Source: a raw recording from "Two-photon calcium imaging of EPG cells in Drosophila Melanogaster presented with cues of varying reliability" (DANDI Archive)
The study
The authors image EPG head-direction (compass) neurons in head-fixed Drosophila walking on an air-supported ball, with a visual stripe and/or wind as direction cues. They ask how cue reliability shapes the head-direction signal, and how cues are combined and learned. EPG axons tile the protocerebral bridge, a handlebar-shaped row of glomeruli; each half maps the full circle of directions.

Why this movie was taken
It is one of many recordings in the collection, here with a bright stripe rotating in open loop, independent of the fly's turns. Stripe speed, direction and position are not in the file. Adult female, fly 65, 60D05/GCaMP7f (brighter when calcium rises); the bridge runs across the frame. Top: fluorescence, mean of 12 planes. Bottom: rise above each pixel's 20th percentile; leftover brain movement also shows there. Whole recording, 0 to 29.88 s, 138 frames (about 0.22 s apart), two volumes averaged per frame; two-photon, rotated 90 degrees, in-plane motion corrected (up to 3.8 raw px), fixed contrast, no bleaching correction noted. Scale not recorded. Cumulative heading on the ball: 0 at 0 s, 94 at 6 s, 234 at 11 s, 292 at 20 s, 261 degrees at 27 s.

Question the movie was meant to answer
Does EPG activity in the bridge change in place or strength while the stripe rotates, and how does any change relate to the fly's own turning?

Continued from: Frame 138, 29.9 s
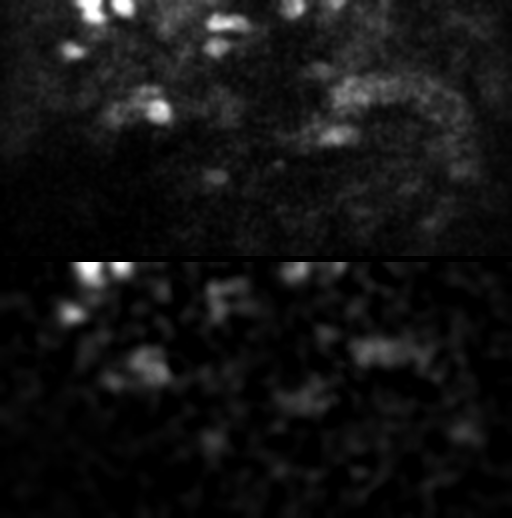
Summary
EPG neurons encode heading as matched calcium peaks in both bridge halves, normally kept compact by recurrent excitation and inhibition, shifted by turning signals and anchored by vision. Here, brain movement probably shaped the first 0.2 s. A credible peak then formed in the inner arch (2.6 to 4.4 s), and activity crossed the map's wrap point to the outer end and outer arch (6.3 to 7.9 s). From about 10 s matched peaks in the inner arch and opposite half rebuilt at 10.0, 13.5, 17.4, 21.2, 25.3 and 28.6 s, near the same place, and gave way in between to activity at the innermost end, as at 24.6 s. This alternation has a period of about 3.8 s. A second wrap crossing came at 22.0 to 22.7 s, and smaller matched shifts at 26.4 and 28.6 to 29.9 s. The gaps need not be silence: an innermost peak should pair with the far outer end of the opposite half, which is nearly dark in this fly. Depth movement probably exaggerated some changes.

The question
Yes, in both place and strength. Peaks were strong and paired at 17.7 s, nearly absent from the arch at 24.6 s and weak at 29.9 s, and activity alternated between the innermost end and the inner arch. The stripe probably paced this. The same fly's other open-loop recording and one of another fly repeat every 3.7 to 3.9 s, two more flies every 1.9 s, whatever each fly's turning, and a closed-loop recording shows no such rhythm. In other work, moving a bar by 90 degrees rotates the EPG phase by about as much (PMC10881393). Stripe speed and position are not recorded, so the link is inferred, and no full one-way sweep around the map is evident. Turning had a weaker, occasional effect: heading changed by about 130 degrees between 4.1 and 10.5 s while the peak returned to a similar place, and second-by-second turns were at best weakly related to peak movement, whereas in the closed-loop recording they matched well. Turns of 76 degrees (6 to 7 s) and 45 degrees (21 to 22 s) did accompany the two wrap crossings, but turns of 47 and 55 degrees before 4 s did not.

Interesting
1. The 3.8 s rhythm appears in two flies and exactly half of it in two others, which points to stimulus speed rather than walking bouts or brain movement. I am fairly confident in the rhythm and moderately in the stripe as its cause. Aligning bridge activity with the stripe log, changing its speed and repeating in darkness would test this.

2. The innermost spot rose as the arch fell (24.6 against 17.7 s). The peak could be moving to a neighbouring heading, neighbouring EPG groups could be competing, or a bright body could be moving through focus. In another fly with both halves visible, the same alternation is a clear matched pair of peaks, so a real move is the most likely. A calcium-insensitive red marker and plane-by-plane analysis would test focus; silencing Delta7 inhibitory neurons would test competition.

3. Different probable somata brightened with different parts of the map: a midline-side group with the outer end (6.3 to 12 s and 22 to 25 s), an edge group with the inner arch and its partner. They probably belong to EPG cells with different headings. Confidence is moderate, since slow depth changes could add to it and both groups were bright at 29.9 s. Tracing somata to glomeruli by photoactivation would test this.

